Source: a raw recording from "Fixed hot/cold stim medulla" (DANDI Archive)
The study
The authors image live larval zebrafish by two-photon microscopy while the water flowing past them is warmed and cooled, and ask how neurons of the medulla represent hot and cold.

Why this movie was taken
It is one of many recordings. Planes were imaged one after another, each during its own run of the same sequence of about 18 min; nobody chose this one for its content, so it may be uneventful. Fish 92, 5 days old, nac -/-; Elavl3-H2B:GCaMP6s, plane index 6, aimed at the medulla; neighbouring regions may be included. The sensor sits in neuronal nuclei: each small spot is a nucleus, brighter when its neuron is active. One grey panel, 0-1068 s, 171 frames, each a 6.3 s average, so faster changes are blurred; 0.893 µm per pixel; fixed contrast. Motion and bleaching are uncorrected, focus can drift, fine speckle is photon noise, and orientation may be rotated or mirrored. Approximate temperatures: 24.5 °C at start; 18.8 by 79 s; 24.5 by 103 s; 29.9 by 165 s; 32.5 by 220 s; about 18 at 414-499 s; about 25 at 541-626 s; about 31 at 656-737 s; 25.2 by 808 s; about 18 at 925-971 s; about 28 at 1008-1024 s; 24.5 by 1050 s; 29.0 at end.

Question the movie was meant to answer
Does nuclear fluorescence change with water temperature in this plane, and if so, where and when?

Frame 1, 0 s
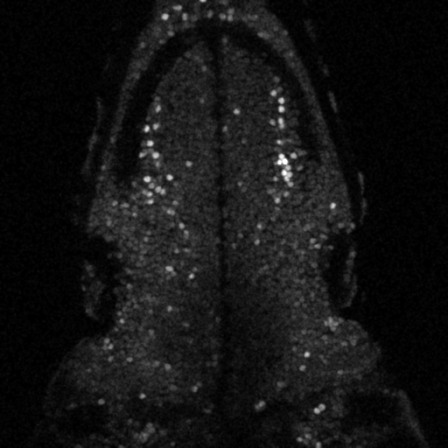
This is the hindbrain of a living 5-day-old zebrafish, where the medulla combines sensory input with circuits for swimming and other motor output. In larval zebrafish, other work shows that trigeminal neurons sense temperature at the skin and drive hindbrain neurons, some tracking temperature itself and others its change or cooling. Warming and cooling the water should now reveal whether neurons here follow heat, cold or change. When neurons fire, calcium enters and reaches the nucleus, where H2B-GCaMP6s brightens and fades over seconds. The reporter therefore shows sustained activity better than individual spikes.

At the 24.5 °C start, most neurons are at a low calcium level: densely packed dim nuclei fill both halves of the brain beside a dark, nucleus-poor midline. The dark bands between cell territories are probably neuropil, fibre tracts or ventricle, which hold few labelled nuclei.

A minority stand out. Bright nuclei form roughly mirrored rows along the lateral margins of the two medial territories, with a tight, especially bright cluster on one side; others are scattered farther along the brain. They could be tonically active neurons, but strong reporter expression would look the same, and a slight tilt could cause the asymmetry. A thermal response cannot be judged from one frame; changes during the coming cooling will be the first test.

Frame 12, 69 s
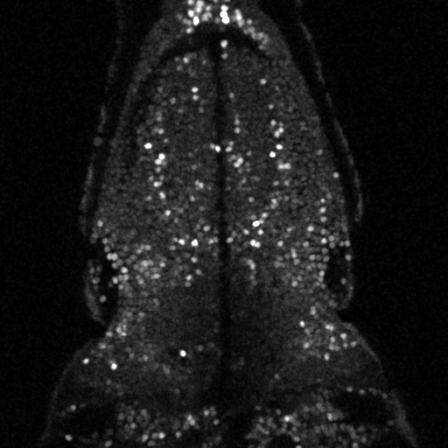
Cooling probably recruits a broad set of brainstem neurons here. From about 25 s, nuclei brighten on both sides beside the lateral dark pockets, then in paired groups flanking the midline and in the tissue at the brain's narrow end, where the gain is strongest late. The build-up over tens of seconds, with many cells still bright at 69 s, fits activity following falling temperature, filtered through the slow nuclear calcium signal. Some cells differ: one bright nucleus beside a lateral pocket peaks near 57 s and has dimmed by 69 s, while cells next to the midline join only at the end. Spontaneous activity or swim-related drive could also contribute; rewarming will test this.

The change from 0 to 13 s is a focus shift, so the tight cluster's disappearance says nothing about its activity. Several nuclei in the mirrored rows stay bright afterwards, still consistent with tonic activity or strong expression.

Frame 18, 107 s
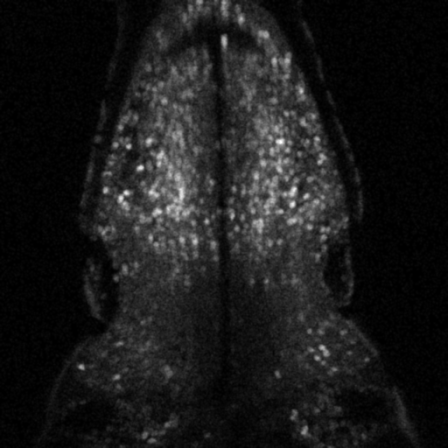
The cooling-recruited neurons switch off as the water rewarms. Nuclei beside the lateral pockets peak at 75 s, near the coldest water, and by 88-94 s have lost most of their gain, while the water is still at about 21-22 °C. A pair at the midline fades in place from 82 to 101 s, and the narrow end fades more slowly. These lateral cells were brighter at the same temperature on the way down, and reporter lag alone would do the opposite, so falling temperature probably matters more than cold itself, although nuclei also shift between 82 and 88 s and focus contributes.

The mirrored rows behave differently: one brightens through 82-88 s while the other barely changes, then both weaken. That makes strong expression alone less likely, though the same drift could mimic it.

At 107 s, a few seconds after warming has stopped at the starting temperature, many nuclei across both medial territories appear bright and streaked along the body axis while the outer skin stays put. The brain probably moved during a swim or struggle. Widespread motor-related firing is plausible, but displacement brings other cells into view, so a heat response cannot yet be claimed.

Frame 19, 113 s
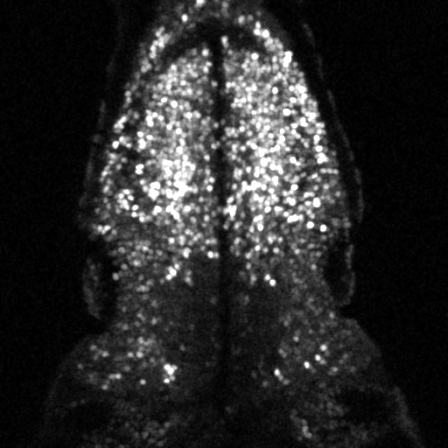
Much of this hindbrain network has now fired together. Within one frame, nuclei throughout both medial territories brighten strongly, from beside the midline to the lateral margins and up into the narrow end. They are round and sharp again, so the streaking at 107 s was movement. The skin and the tissue at the far broad end hardly change, which argues against an optical gain change. A focus shift alone would hardly light so many cells on both sides, but the nuclear mosaic differs clearly from that at 101 s, so many individual nuclei are new to the plane.

The 107 s movement was probably a struggle or strong swim. Motor and arousal-related firing, together with sensory feedback from the movement, would then raise nuclear calcium seconds later. Recruitment is regional: toward the broad end, only small groups flanking the midline and scattered cells gain, and the nucleus-poor zone stays dark.

The water had just finished rewarming to 24.5 °C and is now drifting slightly down, so warming is not driving these cells moment by moment. A delayed reaction to the rewarming remains possible: similar bursts fall at about 107-119 s in a neighbouring plane of this fish and in another fish, though not in every recording. A spontaneous bout would look the same.

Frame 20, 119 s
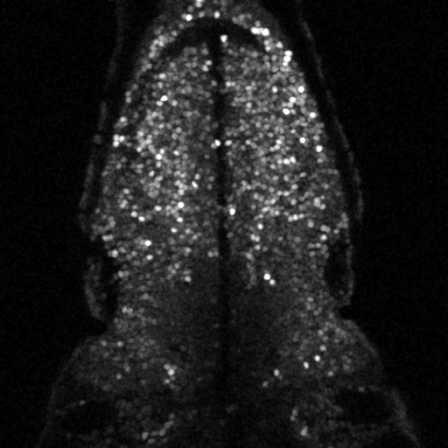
The network-wide burst is already collapsing, about 12 s after it began, with the water near 24 °C and drifting down only slightly. Nuclei across both medial territories dim together within one 6 s frame, most clearly in the dense groups midway along the brain. Temperature has hardly changed, so neurons tracking temperature itself should have kept firing; a brief motor or arousal event fits most of these cells better, although the preceding rewarming may have provoked it. With firing probably over, calcium is being pumped out and the slow reporter is relaxing.

A scattered minority remains bright: nuclei along one lateral margin, a small group flanking the midline toward the broad end, and a few beside the midline, including a pair that now stands out more than at 113 s. Nuclei next to the lateral dark pockets, which gained least, fade least. These could be neurons with longer-lasting motor-related activity. However, the mosaic of nuclei has partly changed, so the tissue is probably still settling in depth, which may exaggerate the drop and the apparent newcomers.

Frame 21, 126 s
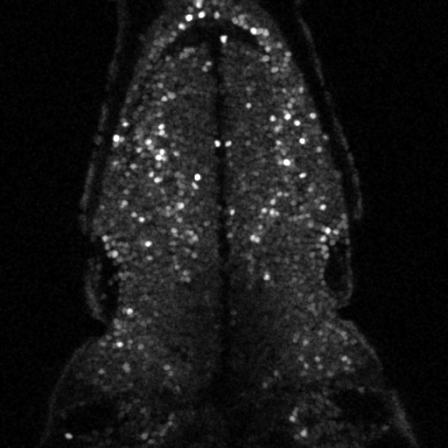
The network-wide burst has now ended for most cells, while the water stays close to 24 °C. The dense nuclei through both medial territories have sunk into a dim, even background, as expected when firing has stopped and calcium is being cleared. With temperature almost constant, this strengthens the case for a brief motor or arousal event over temperature coding in that majority. The small groups flanking the midline toward the broad end, which held up at 119 s, have mostly faded too, so they were probably just slower to decay.

A sparse, bilateral set stays active. The pair beside the midline holds its brightness in place, as do several nuclei in the arc at the narrow end. Scattered nuclei in both lateral columns and one close to the midline stand out more than before. Persistent post-bout firing could explain them, but the mosaic has changed again since 119 s, so the tissue is still moving in depth and many of these may simply have entered the plane.

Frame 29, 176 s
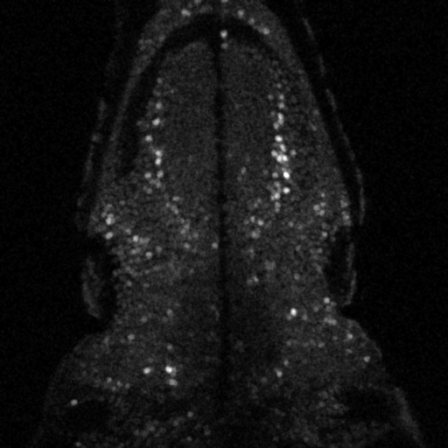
Most of this hindbrain settles back to low activity, and warming to nearly 30 °C at 165 s does not reverse that, so most cells show no broad response to this mild heat. Nuclear calcium falls across both medial territories between 132 and 151 s, starting before the warming begins at about 137 s. The midline pair fades in place until barely visible by 157 s, which favours a decaying post-bout signal over heat coding.

The mirrored rows return abruptly at 132 s as a dark lateral gap reopens, so the brain had still been displaced in depth at 126 s. The rows then stay bright with only modest dimming, suggesting tonic firing or strong expression, although their ends nearest the midline weaken after 157 s.

Nuclei beside the lateral dark pockets barely gain from 157 s on, and a few nuclei toward the broad end stand out by 176 s, when the water has already begun to cool again. These are weak candidates for late warming responders; spontaneous firing or slight drift would explain them equally well.

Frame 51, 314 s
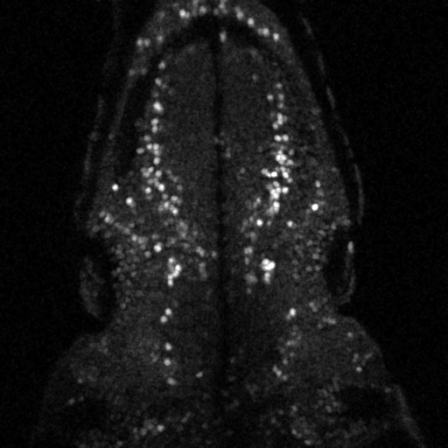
Heating to 32.5 °C probably engages this hindbrain in two waves. The mirrored rows and their inner ends brighten from 207 s and are dense by 214-220 s, as the water passes 30 °C and peaks; groups beside the lateral dark pockets gain only modestly and ease again by 245 s. The narrow end changes much less than it did in the cold. A large depth shift accompanies the rows' onset at 214 s, so that first jump is partly displacement. A neighbouring plane of this fish brightens along its rows at the same time, which supports a real heat drive, though a swim could also recruit them.

A paired cluster flanking the midline follows more slowly. It first appears faintly at 182-195 s, after the earlier warming to 30 °C, and becomes intense by 232-251 s. It keeps its outline and stays bright through 314 s; only one side dims at 283-308 s. This lag and persistence suggest neurons that integrate heat or sustain firing after it.

The nuclear mosaic changes until about 245 s, so depth contributes to both waves. Isolated lateral nuclei that appear with the cluster and then barely change may either share its activity or have entered the plane.

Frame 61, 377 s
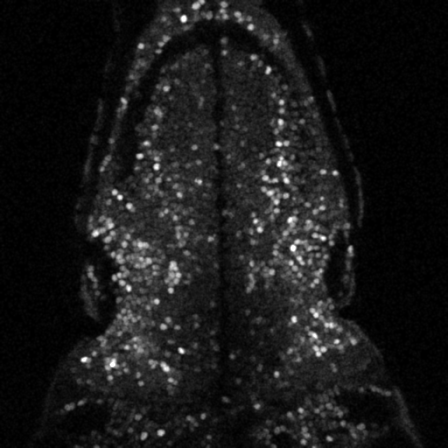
Cooling first leaves heat-linked populations to run down, then switches on a much larger one. The mirrored rows drop abruptly at 327-339 s, just after a small movement streaks one side of the brain at 320 s, and are then nearly flat. Part of that drop is therefore displacement; less heat drive, or the end of the movement, could account for the rest.

Groups beside the lateral dark pockets and toward the broad end stay flat while the water falls from 31.6 to about 25 °C, then gain from about 358 s and climb steeply, roughly doubling by 377 s. Falling temperature alone is therefore not enough: these cells seem to need water at or below the starting temperature as well. Recurrence after the first cooling, and the same onset in a neighbouring plane of this fish, make a chance swim an unlikely main cause.

The paired cluster stays bright until the water is back near 25 °C. One side then fades gradually from 358 s and the other from about 371 s, with the outline still visible at 377 s. Such staggered, gradual fading fits falling calcium, although the rows' reappearance at 377 s shows that depth shifts too.

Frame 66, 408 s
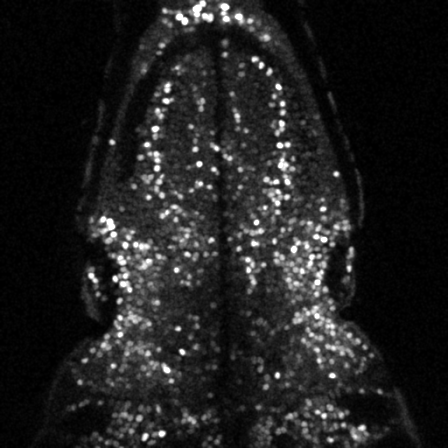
Sustained cooling toward 18 °C now draws in more of the hindbrain in stages. The lateral groups beside the dark pockets stay active throughout, as expected for a drive lasting as long as the cooling. At the narrow end, cells at the tip brighten progressively while those along its flanks fade. From about 390 s, nuclei close to the midline join on both sides. In the first cooling, too, the tip gained most late and midline cells joined last, so this order probably reflects slower integration of cold input, or neurons needing colder water.

Between 402 and 408 s, the mirrored rows, lateral groups and midline cells brighten together, mostly in place. Neighbouring planes of this fish and another fish reach their maximum at the same stage of cooling, so the surge is more likely evoked by the cold than by a chance swim, whether directly or through motor drive and arousal that cold provokes.

The rows become brightest in near-coldest water, so heat cannot be their only drive. They may respond to both extremes, or to motor state, with residual drift contributing.

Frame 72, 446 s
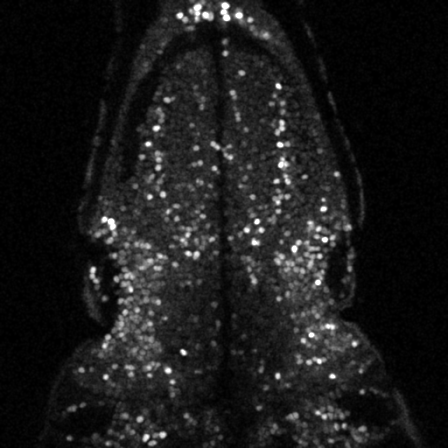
Holding the water near 18 °C does not keep most of this cold-recruited network at its peak. Lateral groups beside the dark pockets, the mirrored rows and cells near the midline stay strongly active through 415-421 s, then dim over the next 25 s. The column flanking the midline loses almost half its brightness in place. The nuclear mosaic is unusually stable from 421 to 446 s, both here and toward the broad end, so this is falling calcium rather than drift. Once cooling stops, neurons driven by falling temperature would lose input, while cold-driven ones could adapt; a shared arousal surge at 402-408 s may also be decaying.

The decline is incomplete. Many lateral nuclei remain moderately bright, and the narrow-end tip holds up while its flanks fade, so a sustained cold signal is possible, though strong expression could contribute.

The midline cells' fading in steady cold weakens my 408 s suggestion that they simply need colder water.

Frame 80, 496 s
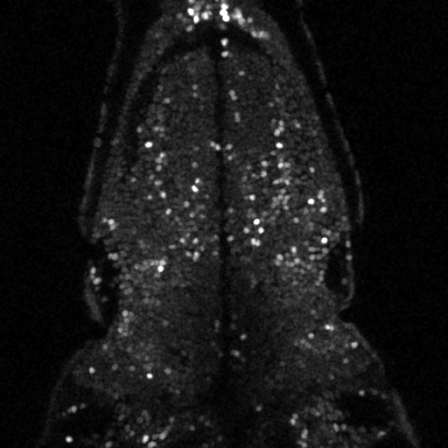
The cold-recruited network continues to wind down although the water is still near 18 °C, so most of these neurons do not hold a steady cold signal. The lateral groups beside the dark pockets and toward the broad end fade progressively, and the column flanking the midline is faint by 490 s. The mirrored rows continue their decline to about 465 s with the nuclear mosaic largely preserved, then level off. This fits loss of a falling-temperature drive, or adaptation; slow drift may add to it.

A minority persists. The narrow-end tip dims by about a quarter to 484 s but recovers by 496 s, and midline nuclei just behind it brighten in place, making them the best candidates for a sustained or slowly integrated cold signal. One nucleus between the midline and a row switches on at about 471 s and stays bright, and a small cluster on one side of the midline barely changes, so spontaneous or tonic firing is equally plausible for these.

By 490-496 s, cells between the midline and one row are slightly brighter on that side only. This could be spontaneous or turn-related activity, or tilt; a uniform thermal drive is less likely.

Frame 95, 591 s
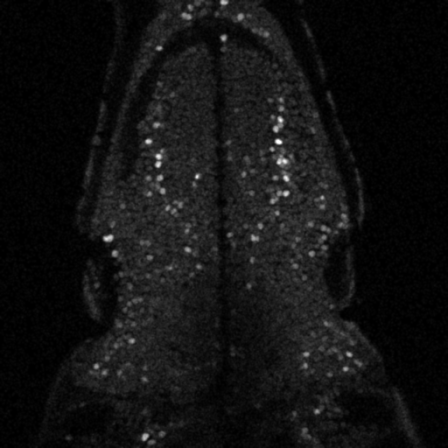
Rewarming to about 25 °C switches off most of what remained of the cold-recruited activity. Lateral groups beside the dark pockets are much dimmer by 515 s, and the narrow-end tip falls by 534-540 s. The tip had outlasted the other groups in the cold, so its drop strengthens the case for sustained cold coding, though its partial return at 559 s and a changing nuclear mosaic mean drift contributes. No network-wide burst accompanies or closely follows this warming, unlike at 113 s.

The one-sided cells between the midline and one row outlast the cold, remaining active until about 540 s and fading by 559 s. Spontaneous or turn-related firing still fits best. On the other side, a pair of nuclei near the midline stays bright through cold, warming and the neutral plateau, dimming only at 591 s; one of them was already active in the cold. Spontaneous or tonic firing is therefore likelier than a response to warming.

The mirrored rows are quiet but never silent. One row dips as the brain shifts in depth at 553-565 s and is somewhat brighter by 591 s, while the other hardly changes. Tonic firing plus slight drift explains this without a temperature response.

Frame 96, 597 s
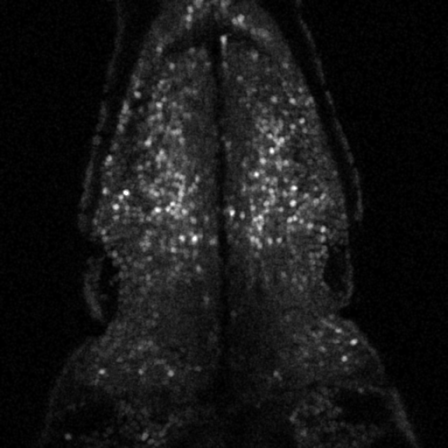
A second network-wide burst sweeps this hindbrain, this time with the water steady near 25 °C. Within one 6 s frame, nuclei brighten densely on both sides, from the lateral margins inward and most strongly between the narrow end and the lateral dark pockets. The strip beside the midline and the tissue toward the broad end gain little, and the skin stays the same. With no temperature change to drive it, a spontaneous struggle or swim with arousal is the likeliest cause. The resemblance to 107-113 s strengthens the motor reading of that event and shows that a thermal trigger is not required.

The brain has also shifted in depth: the dark gap along one row has largely filled in, and the mirrored rows give way to a different mosaic, which resembles the one exposed at 107-119 s, as expected if the same movement lifts or lowers the brain in the same way. The rows' disappearance is therefore not evidence that they stopped firing, and some bright nuclei are newcomers. So many bright cells on both sides still suggest real recruitment, but how much is calcium and how much is displacement cannot be settled until the tissue returns.

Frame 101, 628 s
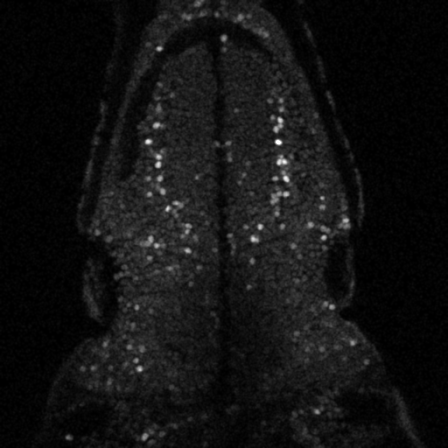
The network-wide burst dies away within about 12-20 s while the water stays near 25 °C, so it was a brief event unrelated to temperature, most likely a struggle or swim with arousal. The dark gap reopens and the rows begin to reappear at 603 s, yet many nuclei around them and toward the lateral pockets are still bright, more on one side, and then sink into a dim background by 609-616 s. Their glow outlasting most of the displacement supports real recruitment followed by calcium clearance, though residual settling probably exaggerates the drop.

The mirrored rows are sharp and bright again by 616-628 s, confirming that their disappearance was largely displacement; tonic activity or strong expression fits their persistence. A midline pair is brightest at 609 s and fades by 628 s, possibly post-bout decay. One nucleus between midline and row flickers frame to frame, so spontaneous firing or slight depth jitter cannot be separated. The surviving pattern gives a quiet baseline for the coming warming.

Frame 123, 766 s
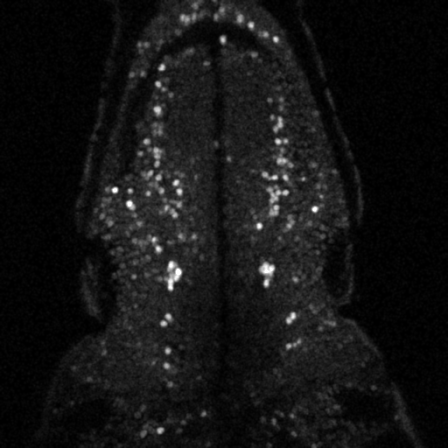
Heating to about 31 °C again engages the hindbrain in sequence. Nuclei beside the lateral dark pockets change little by 653 s and gain only modestly by 672 s. The mirrored rows and their ends nearest the midline brighten abruptly at 660 s, as in the first heating, and stay dense through the warm plateau. A depth shift at 660 s contributes to that jump. As the water cools, the rows dim from about 741 to 766 s with a stable mosaic, while the paired cluster and isolated lateral nuclei hold their place and brightness. That makes falling calcium in the rows likelier than defocus. This repeat of the first heating, seen in a neighbouring plane too, supports a partly heat-driven role for the rows, although motor state may also contribute.

The paired cluster is barely present at 666-672 s, well visible by 697 s and still brightening at 760-766 s, some 100 s after the water became warm, with the same isolated lateral nuclei as before. In steady neutral water at 578-628 s, similar neighbouring nuclei were visible but the cluster was dark. Slow, lasting heat activity is therefore likelier than strongly expressing cells drifting into view, though the depth match is imperfect.

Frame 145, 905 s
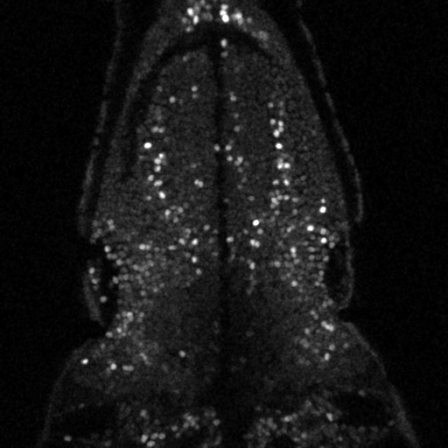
Cooling recruits this hindbrain a third time, again in stages. Nuclei beside the lateral dark pockets brighten slightly by 792-823 s as the water falls through about 26-25 °C, then dim by 861 s while cooling stalls near 24 °C. They brighten again on both sides by 905 s, once the water drops below that, together with lateral groups toward the broad end. As in the second cooling, falling from 31 to about 26 °C recruits almost nothing, so these cells probably need both falling and cool water. The narrow-end tip climbs from about 861 s while its flanks fade, and nuclei near the midline join mainly by 905 s. This repeats the 358-408 s order, so slower integration or a need for colder water remains likely for these late cells. The mirrored rows, dim at 861-880 s, also regain some brightness by 905 s.

The paired cluster fades on both sides from about 785 s to roughly half by 810-817 s, keeping its outline, and is gone by 836 s. It again outlasts the heat and fades as the water returns to about 25 °C. Gradual fading in place favours falling calcium in heat-linked neurons; a depth shift at about 823 s probably hastens its final disappearance.

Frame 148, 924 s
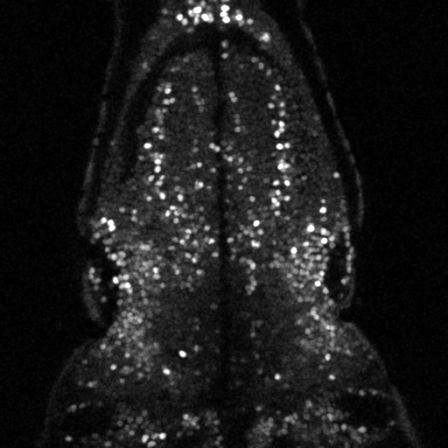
The cold-recruited network reaches a new peak as the water approaches 18 °C. Nuclei beside the lateral dark pockets and toward the broad end brighten on both sides, mostly at 917-924 s, while the narrow-end tip gains throughout and lights more cells. The mirrored rows strengthen and extend toward the narrow end, and a small column beside the midline brightens in place, clearly on one side only.

This closely repeats 402-408 s, when the same populations rose together in near-coldest water. Recurrence at the same stage of cooling makes a chance swim less likely as the sole cause: either cold drives these cells directly, or it reliably raises motor and arousal drive.

Nuclei at the inner end of one row appear abruptly at 911 s while part of the opposite row weakens, then recovers by 917-924 s, so a brief shift or tilt contributes. The lateral and tip gains continue afterwards, favouring real calcium rises there. Whether they fade during the coming cold hold will test for adaptation again.

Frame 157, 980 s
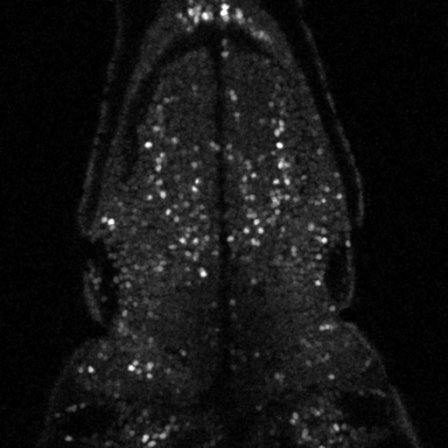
The cold-recruited network fails to hold its peak in steady cold, so the adaptation test set at 924 s comes out as it did at 415-496 s. Nuclei beside the lateral dark pockets and toward the broad end dim from about 930 s, almost as soon as the water levels off near 18 °C, and the small column beside the midline fades in place, well before rewarming begins. Loss of a falling-temperature drive, or adaptation to cold, explains this better than steady cold coding.

Other cells last longer. The mirrored rows decline from about 936 s but remain visible. The narrow-end tip keeps about three quarters of its peak at 968 s, and small groups flanking the midline midway along the brain are still clearly active at 980 s, perhaps carrying a more sustained cold or motor-state signal. The broad drop by 980 s coincides with early rewarming, but the mosaic changes and the tip blurs, so a depth shift contributes.

One nucleus near the midline brightens from about 955 s as its neighbours fade, and a one-sided cluster toward the broad end stands out at 980 s. Spontaneous firing or drift is as likely as a response to warming.

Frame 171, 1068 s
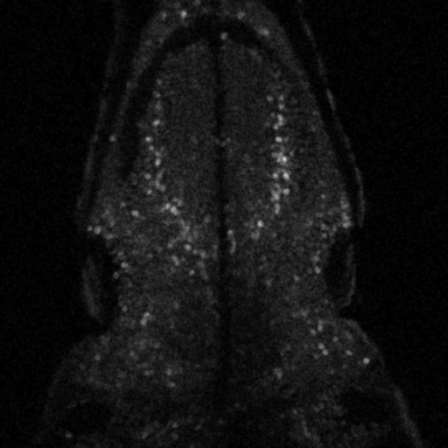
Rewarming shuts down most of what remained of the cold-recruited activity. The groups flanking the midline, still bright at 980 s, thin out by 993 s and are nearly silent by 1011 s, and the narrow-end tip has already fallen by 993-999 s. As in the earlier rewarming, this supports cold-linked firing, although the changing mosaic exaggerates the drop. Lateral clusters toward the broad end stay bright at 993-1011 s, then fade in warm water; drive from rising temperature is possible, but so is drift.

The brief visit to 28 °C evokes no broad heat response, and neither rows nor paired cluster brighten. Both had lit up in water of about 30 °C or more, so the warming was probably too mild or too short.

Two intense nuclei beside one lateral pocket switch on at 1030 s as the water cools again, hold until 1055 s and are gone by 1068 s; a cooling response is possible, or drift. At 1055 s, cells in and between the rows brighten on both sides in one slightly blurred frame and fade by 1062-1068 s while the water rewarms to 29 °C. This looks like a third, smaller movement-linked burst rather than a thermal response. The mirrored rows persist at both temperature extremes, favouring tonic or state-dependent firing with thermal modulation.

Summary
In this larval hindbrain, temperature information from the skin probably reaches neurons that also serve motor control and arousal; calcium from their firing brightens nuclear GCaMP6s seconds later. Cooling recruited the broadest bilateral activity: at 25-75 s, 358-421 s and 880-924 s, nuclei beside the lateral dark pockets brightened, roughly tripling at the peaks, with the narrow-end (probably caudal) tip and midline cells strengthening later. Cooling from 31 to about 26 °C recruited almost none of them, so they seem to need water that is both falling and near or below the starting temperature. During the two long cold holds (415-496 s, 924-971 s) most lateral cells faded while the water stayed cold, as expected for a falling-temperature drive or adaptation. The tip persisted longer, and rewarming removed most of the remainder. Heating above about 30 °C brightened the mirrored rows at 207-220 s and 660-672 s, the lateral groups only modestly, and was followed by a slowly building paired cluster that lasted until the water was back near 25 °C. Milder warming to 28-30 °C, near 165 and 1008-1024 s, evoked no broad response. The rows also stayed active in cold and neutral water, suggesting tonic firing modulated by temperature or behavioural state. Two network-wide bursts, at 113 and 597 s, each decayed within about 20 s and were probably movement-related; a smaller one followed at 1055 s.

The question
Yes for populations, only partly for single cells. Nuclear fluorescence does change with temperature. The best evidence is bilateral brightening near 69-75, 402-421 and 917-924 s, centred on the lateral groups, with tip and midline recruitment; the 446 s frame still shows it, against quiet near-neutral water at 628 s. Cold responses of the same timing occur in other planes of this fish and in another fish. Heat activity repeats in the rows at 207-220 and 660-672 s. The paired cluster follows at 232-364 and 697-817 s; it fades gradually in place and is dark in neutral water, so it is probably heat-linked, though depth is not perfectly matched. Cold coding cannot be cleanly separated from cooling-rate coding, adaptation or temperature-evoked movement, because behaviour was not recorded. The tissue shifts reversibly along the body axis with temperature, by up to about 7 µm, and depth shifts too, so individual cells need traces matched in three dimensions.

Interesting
1. Narrow-end tip cells outlast lateral cells in cold (446-496 s, 942-967 s). Lateral neurons may signal cooling or adapt, while tip neurons integrate or sustain cold input. Moderate confidence; drift contributes. Test with cold steps of different rates and durations, using volumetric imaging and single-cell registration.

2. The mirrored rows are active at 0, 446, 628 and 1068 s, across neutral, cold and warm water, and brighter at both extremes than in between. They could be a tonic, state-dependent population that temperature modulates. Confidence is high that activity or expression persists, low on function or cell type. Test with an activity-independent nuclear marker, transmitter labelling and simultaneous tail recording.

3. The bursts at 113 and 597 s recruit many of the same regions and expose a similar displaced plane, the first just after rewarming had ended, the second in steady 25 °C water. Shared arousal or struggle circuitry could explain both; a burst at a similar time after the first rewarming in two of four other recordings suggests that rewarming sometimes provokes one. Moderate confidence, since tissue displacement accompanied both. Test by recording motor-nerve activity in paralysed fish, asking whether bursts and thermal responses persist without movement.

